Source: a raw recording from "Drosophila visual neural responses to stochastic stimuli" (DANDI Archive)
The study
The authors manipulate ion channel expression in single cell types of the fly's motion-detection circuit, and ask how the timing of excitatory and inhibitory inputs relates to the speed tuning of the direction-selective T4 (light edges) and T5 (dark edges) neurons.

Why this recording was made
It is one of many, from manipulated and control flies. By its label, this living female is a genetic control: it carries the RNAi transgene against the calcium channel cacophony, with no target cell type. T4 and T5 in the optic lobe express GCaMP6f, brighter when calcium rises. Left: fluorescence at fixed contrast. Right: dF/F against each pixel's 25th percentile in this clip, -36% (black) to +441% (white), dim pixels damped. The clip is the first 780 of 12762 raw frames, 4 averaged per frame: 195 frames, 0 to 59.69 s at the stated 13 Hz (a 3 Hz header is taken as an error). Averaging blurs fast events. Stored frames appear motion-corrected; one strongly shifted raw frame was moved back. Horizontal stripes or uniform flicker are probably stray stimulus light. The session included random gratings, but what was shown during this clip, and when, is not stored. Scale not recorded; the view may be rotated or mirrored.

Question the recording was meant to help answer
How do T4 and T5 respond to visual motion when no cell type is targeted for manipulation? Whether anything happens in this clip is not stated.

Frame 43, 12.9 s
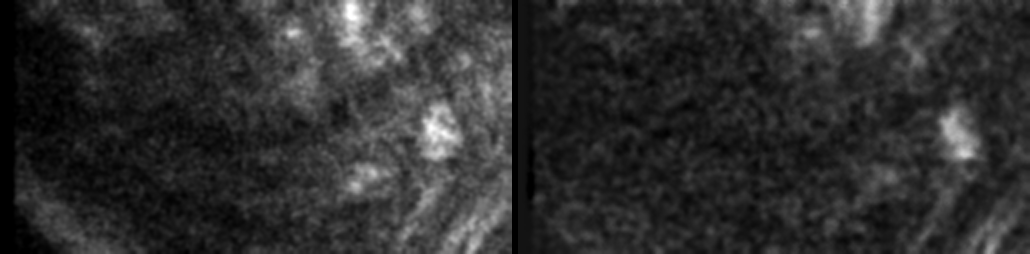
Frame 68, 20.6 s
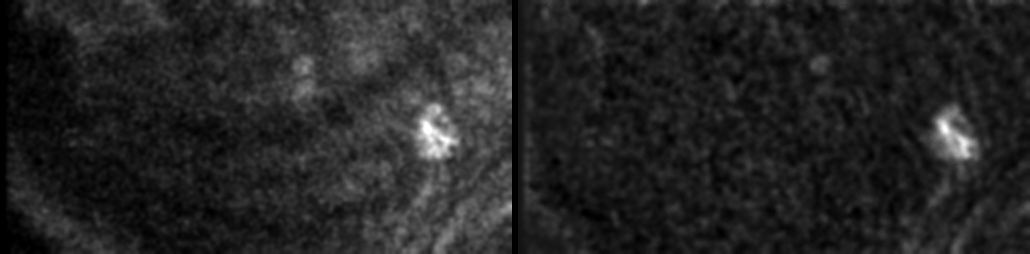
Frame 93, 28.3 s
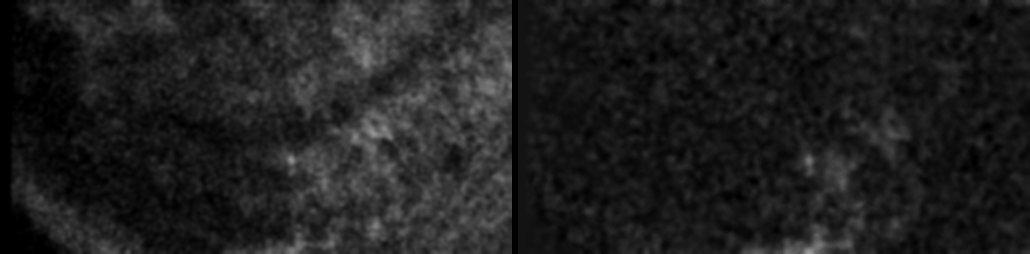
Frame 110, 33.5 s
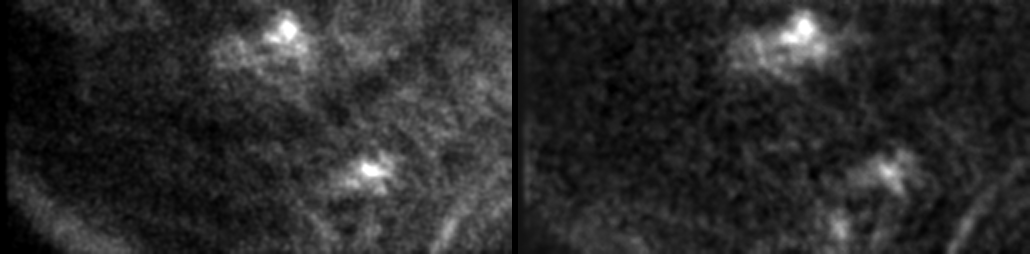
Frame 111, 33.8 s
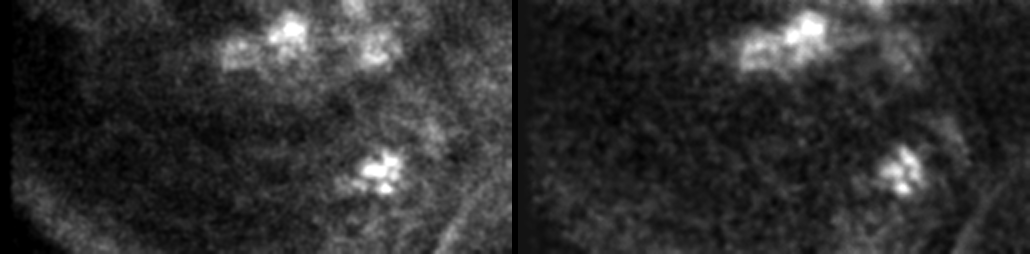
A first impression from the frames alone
Slow activity between bouts is concentrated in the periods when diffuse light stays raised. Seen: the margin strands are clear at 12.9-16.9 s, 22-25 s, 33-34 s and 41-44 s, the paired spot at 15.7-20.6 s and 42.2-43.1 s, and the sustained cluster at about 18.5-23 s. By the notes, diffuse light is raised from about 9 to 23 s and from 33 to 46 s, so nearly all this slow activity falls in those periods. The strands are absent or barely visible at 28-32 s and 49-56 s. A faint streak at 0 s and a faint line at 27.1 s are exceptions. Inference: a subset of processes may carry sustained, luminance-dependent calcium between motion responses, perhaps through tonic input from light-driven cells or released inhibition. The notes discussed each item alone and called them spontaneous or a depth shift. Two bright periods are few, so coincidence remains possible.

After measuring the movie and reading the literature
Motion-cell activity lingers while the screen stays bright
In one fly, three patches of motion-detecting cells were active between bursts of visual motion in bright spells (all three in the first, two of three in the second) but in none of three dark spells; one of five other flies showed a clear similar bias, and the cause is untested.

What could not be tested comes first: the clip (780 of 12762 raw frames) has two bright spans, each following a sweep in which light rises, so luminance itself cannot be separated from an after-effect, and no mechanism was tested. The repeat test came out weak: clear in 1 of 5 other flies.

T4 and T5 neurons are expected to signal moving edges and otherwise stay quiet. In this fly broad bouts occur near 9-13, 24-26, 33-36, 46-49 and 57 s onward. Light outside the tissue rises across the first, third and fifth and falls across the second and fourth, and five other flies follow the same schedule. I infer light and dark edges with the screen held between them.

Between bouts, three of three structures are active in the first bright span, two of three in the second, and none in three dark spans. The strands also keep a steady level: 104 and 108 units above their surround in bright, 52-57 in dark. The step survives shift and time regression (53, SE 5) and shift matching (57). Whole-field image similarity does not differ between bright and dark, arguing against a focus change. Uniform stray light is removed by the surround, and four-frame averaging cannot create seconds-long local signals. The first reader's list needs trimming: strand peaks at 13-16 and 32.5-34 s adjoin sweeps, and the latter precedes the rise in light. The cluster does not recur in the second bright span.

In other flies, with noise equalised, the true bright pair ranks first clearly in one, first on about three blocks in another, and second in three. Correlated events occur in 6 of 20 bright windows and 2 of 25 dark windows outside the discovery fly, p=0.11. Two flies show activity in the dark, so bright light is not required. Event times do not agree between flies, which argues against an unseen common stimulus.

The favoured explanation, at about 35%, is light-dependent ongoing activity. The nearest paper opened shows Mi9 active in darkness and silent in light, with tonic glutamate holding T4 down (PMC8891015). What is left as new is the calcium correlate between sweeps. Rivals are an after-effect of light-edge motion (25%) and retinal movements over a lit scene (20%; PMC10103069). The source paper's text could not be opened; its record and targeted searches did not show the result. The observation is real in this fly after trimming, its generality is weakly supported, and its cause is open.

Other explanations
1. Seconds-long after-effect of light-edge motion (about 25%). For: each bright span follows such a sweep; activity declines from bright1 to bright2 in main; in rec_15982775 the correlated excess is only in the first half of each bright span. Against: spot, cluster and strand rises begin 2-8 s after the sweep; strand level is flat at 36.6-41 s. Not separable from luminance here.
2. Retinal saccades or self-motion creating image motion only when the screen is lit (about 20%). For: retinal saccades occur in a stationary scene and activate visual neurons (PMC10103069); events are not locked across flies (mean pairwise r 0.12 and 0.02). Against: one to three local patches rather than many cells, and a steady strand step. Image shift speed in main is not higher in bright (1.1-1.7 v 1.8-1.9 px/frame), though it is higher in bright1 in rec_15982313.
3. Chance concentration of rare spontaneous events (about 12%). 8/24 bright v 2/30 dark windows p=0.016 with the discovery fly, 6/20 v 2/25 p=0.11 without; windows are not independent.
4. Lateral or axial shift (about 5%). Lateral: R2 0.17 and the matched-shift difference remains. Axial: no light-state difference in whole-field image similarity; a local depth change at the corner is not excluded.
5. Stray light or its noise (about 3% for main). Local surround removes uniform light; noise-matched main still ranks first at all three thresholds. In other flies noise did matter: rec_15982350 lost first rank.

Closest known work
Nearest: PMC8891015 (passages opened): Mi9 is continuously active in darkness and silenced by light; tonic glutamate clamps T4 through GluCl-alpha. Same: predicts greater T4 excitability in light. Differs: electrophysiology; the passages read do not report T4/T5 calcium during a held bright screen. What is left as new: a calcium correlate between motion bouts, seen clearly in main and one other fly.
PMC10103069 (passages opened): retinal saccades in a stationary scene activate lobula-plate tangential cells. Differs: cell type, voltage, no bright-versus-dark hold.
PMC8967382 (passages opened): L1 and L3 carry sustained luminance signals, L2 does not. Differs: lamina neurons.
PMC8371135 (passages opened): Tm9 responds negatively to ON flashes; Tm9, Tm2 and CT1 give ON information to T5. Differs: inputs, not ongoing T4/T5 calcium.
Two searches aimed at static or spontaneous T4/T5 calcium returned no matching title.

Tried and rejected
Counting blocks above a dF/F threshold: higher in bright in nearly all flies, but negative crossings also rise, so stray-light noise contributes. In a check the z-score count after removing each span's median showed no bright excess in rec_15982728 and a mixed one in rec_15982313. The unmatched label test was replaced by the noise-matched one with a wider grid, which lowered rec_15982350. Lagged covariance shows bright excess mainly in main bright1, rec_15982879, rec_15982313 and rec_15982775, none in rec_15982728, and little above shuffle in rec_15982350. The 'sig%' output of a check was zero even for the obvious cluster and was discarded as a coding fault. Layers and T4 v T5 identity could not be assigned.
Could processing have made it? The clip is 780 of 12762 raw frames, so only two bright spans are sampled and later cycles might differ; 4-frame averaging blurs time (0.31 s) but cannot create seconds-long local activity; the imaging is one plane with no projection; stored motion correction could move strands by pixels, addressed by shift matching.

